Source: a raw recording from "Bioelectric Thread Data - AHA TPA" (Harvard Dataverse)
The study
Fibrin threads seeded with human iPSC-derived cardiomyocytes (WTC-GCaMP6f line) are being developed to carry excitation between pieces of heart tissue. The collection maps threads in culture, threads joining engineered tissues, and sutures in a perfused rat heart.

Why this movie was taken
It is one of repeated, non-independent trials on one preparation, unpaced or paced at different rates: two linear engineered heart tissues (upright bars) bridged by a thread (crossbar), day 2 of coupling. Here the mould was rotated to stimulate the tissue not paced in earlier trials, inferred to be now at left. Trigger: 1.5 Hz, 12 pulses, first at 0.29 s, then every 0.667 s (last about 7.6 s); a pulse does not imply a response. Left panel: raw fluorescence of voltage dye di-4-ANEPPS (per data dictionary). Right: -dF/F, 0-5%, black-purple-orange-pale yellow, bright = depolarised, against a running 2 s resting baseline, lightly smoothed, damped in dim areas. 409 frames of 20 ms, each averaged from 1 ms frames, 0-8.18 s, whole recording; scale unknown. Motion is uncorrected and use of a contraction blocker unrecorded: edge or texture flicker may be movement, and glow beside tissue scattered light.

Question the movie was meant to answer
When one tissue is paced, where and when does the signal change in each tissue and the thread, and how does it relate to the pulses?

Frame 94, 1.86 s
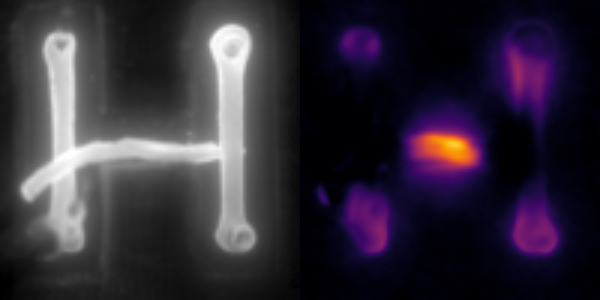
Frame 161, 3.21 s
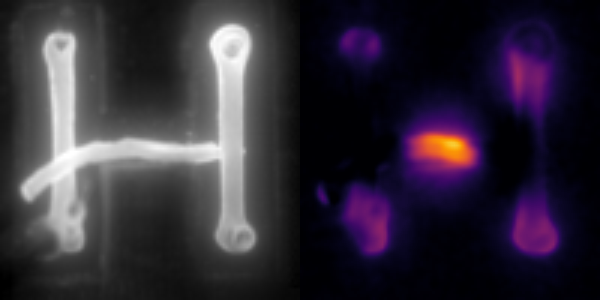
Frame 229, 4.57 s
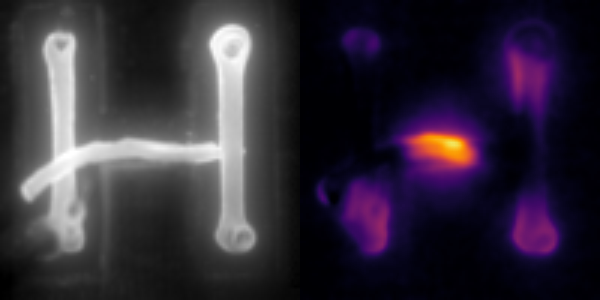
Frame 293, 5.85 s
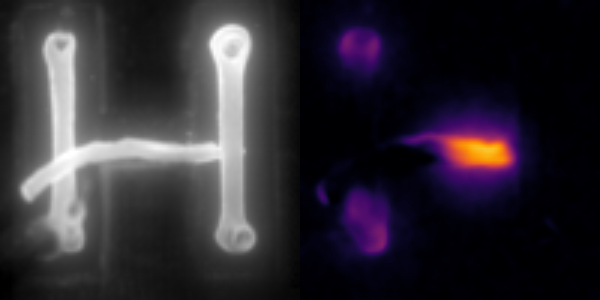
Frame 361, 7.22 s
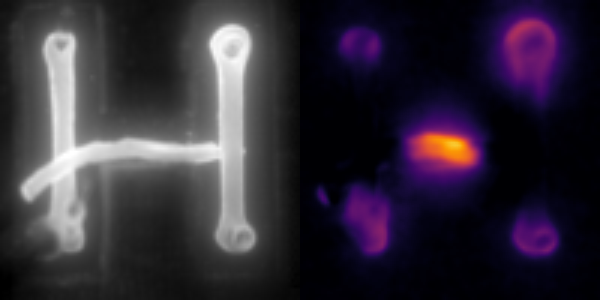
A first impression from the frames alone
The thread fails to fire after it has already repolarised. Seen: the mid-thread signal lasts only about 0.25 s per beat, and the thread at the crossing is dark by 4.57 s. The left tissue's next beat reaches the upper shaft at about 4.74 s, and the thread still does not answer. Failure therefore came after at least roughly 0.2 s of optical rest, not during the previous action potential. Established: excitability can recover more slowly than voltage (post-repolarisation refractoriness), especially in partly depolarised cells or where few junctions feed a larger load. Inference: the limit is probably slow recovery of sodium or calcium channels, or marginal current at the contact, rather than long action potentials. Drugs or maturation that shorten the action potential may then not help, whereas more junctions or a more negative resting potential might.

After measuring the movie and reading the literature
Thread misses a beat after electrically recovering
In one lab-grown preparation, a heart-cell thread took longer and longer to answer the tissue driving it, then missed a beat about a quarter of a second after its own signal had returned nearly to rest.

The cause cannot be settled from these films: no stimulus was given to the thread itself, no membrane potential was measured, and the 1 ms data were not available. What follows separates the timing, which is seen, from the mechanism, which is not.

The left tissue's wave climbs past the crossing on every beat. The thread follows until 4.72 s, when the left tissue arrives on time and the thread stays silent until 5.43 s. The thread's previous action potential at the crossing was 90% over 0.27 s earlier; in the raw channel the gap is 0.18-0.26 s depending on where along the thread it is taken. Just beyond the crossing the raw signal was within about 2% of rest. At the crossing a 19% signal remains, but a similar hump precedes conducted beats and is best read as tissue beneath. A hidden depolarised layer could sit only in those mixed pixels or, weakly, beside them.

The reader missed the pattern. The delay lengthens from 97 to 149 ms, a beat drops, and the delay resets to 40 ms: a Wenckebach sequence. All three sister recordings show drops too, and 6 of 6 drops follow 90% repolarisation. Two slow-rate films show none, though there the wave enters by the other end.

Slow recovery of excitability is supported, not proved. In 4 of 4 scorable post-pause beats the thread conducts about 20% quicker far from the contact, with no longer action potential, in raw as in processed data. Against a simple refractory limit: rest intervals of failed and conducted beats overlap; the left tissue's drive falls to half at about the moment the thread would normally fire; delay at a given rest interval grows during each recording, and the first drop comes at 4.1-4.7 s in all four, so light exposure or rate accumulation may contribute. The tissue also slows slightly before drops.

Could processing make it? The 2 s running baseline and clipping could distort small residuals and amplitudes, and 20 ms averaging limits timing, but the drop, the gap and the faster post-pause conduction survive on the raw channel. Light mixing at the crossing could bias delays there.

I judge joint slow recovery and a marginal contact about 60% likely; channels, junction number and the drug prediction are untested. The record does not mention dropped beats and no source paper was found. The nearest paper opened maps the same growing step delay and drop in rabbit AV node (PMC10154624). What is new is the engineered contact and the measured gap, in one preparation.

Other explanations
- Pure source-sink limit (contact current too small or too brief): about 20% alone, probably a contributor. For: delays up to 189 ms; the drive wanes about when the thread would fire. Against: the thread conducts faster after a pause far from the contact (4 of 4), although that does not show what fails at the contact.
- Contact cells still depolarised (the reader's refuter): about 10%. Against: the raw crossing trace before failure matches that before success. Not excluded: thread and tissue share those pixels (19% mixed signal), and x=26 keeps 5-7.5%.
- Slow change within each recording (light or dye effect, rate accumulation): about 25% as contributor, 5% as sole cause. For: the first drop comes at 4.1-4.7 s in 4 of 4 recordings, and delay at a given DI grows with time. Against: the pause resets the delay at once.
- Left tissue failing: rejected as a whole; its wave passes the crossing and reaches the top on each beat. It slows slightly before drops (Lbot to shaft 262 to 272 ms, and to the top 514 to 537 ms, main movie), so a small source-side change remains possible.
- Motion, baseline or display artefact: rejected for the drop (raw channel shows it). Thin edge lines on the thread in the pause are probably movement.

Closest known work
Nearest: PMC10154624 (passages opened): di-4-ANEPPS mapping of rabbit AV node. The atrium-to-node step delay grows (26 to 89 ms) while onward conduction stays stable, then a beat drops; Wenckebach appears at cycle lengths much longer than the node's refractory period. Same: growing step delay at an interface, then a drop. Left as new: an engineered hiPSC thread contact, and the gap between thread repolarisation and the failed arrival.
- PMC6004416 (passages opened): stem-cell cardiomyocytes on fibrin microthreads, calcium conduction velocity 3.7-24 cm/s. In the passages read, no coupling to tissue and no block.
- PMC7031392 (passages opened): velocity and AP restitution in hiPSC-CM rings; no junction failure in the passages read.
- PMC6121112 (abstract only): simulations of slow recovery of excitability.
- PMC5874259 (abstract only): source-sink mismatch and functional block.
Post-repolarisation refractoriness behind Wenckebach block is established knowledge from memory; searches in checks found no open paper testing it in an hiPSC thread.

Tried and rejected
- A single fixed refractory limit: conducted and failed DIs overlap, and delay depends also on time in the recording.
- Premature left beat: latency constant.
- Sub-threshold thread hump at 4.6-4.9 s as a local response: matches the foot before conducted beats and decays within about 10 px, like light from tissue below; not separable at this resolution.
- Larger crossing amplitude after a pause as evidence of recovery: only 3-4% away from the tissue in raw data.
- The 50%-window printout for shaft y=46 in a check merged two beats; APD50 from checks used instead.

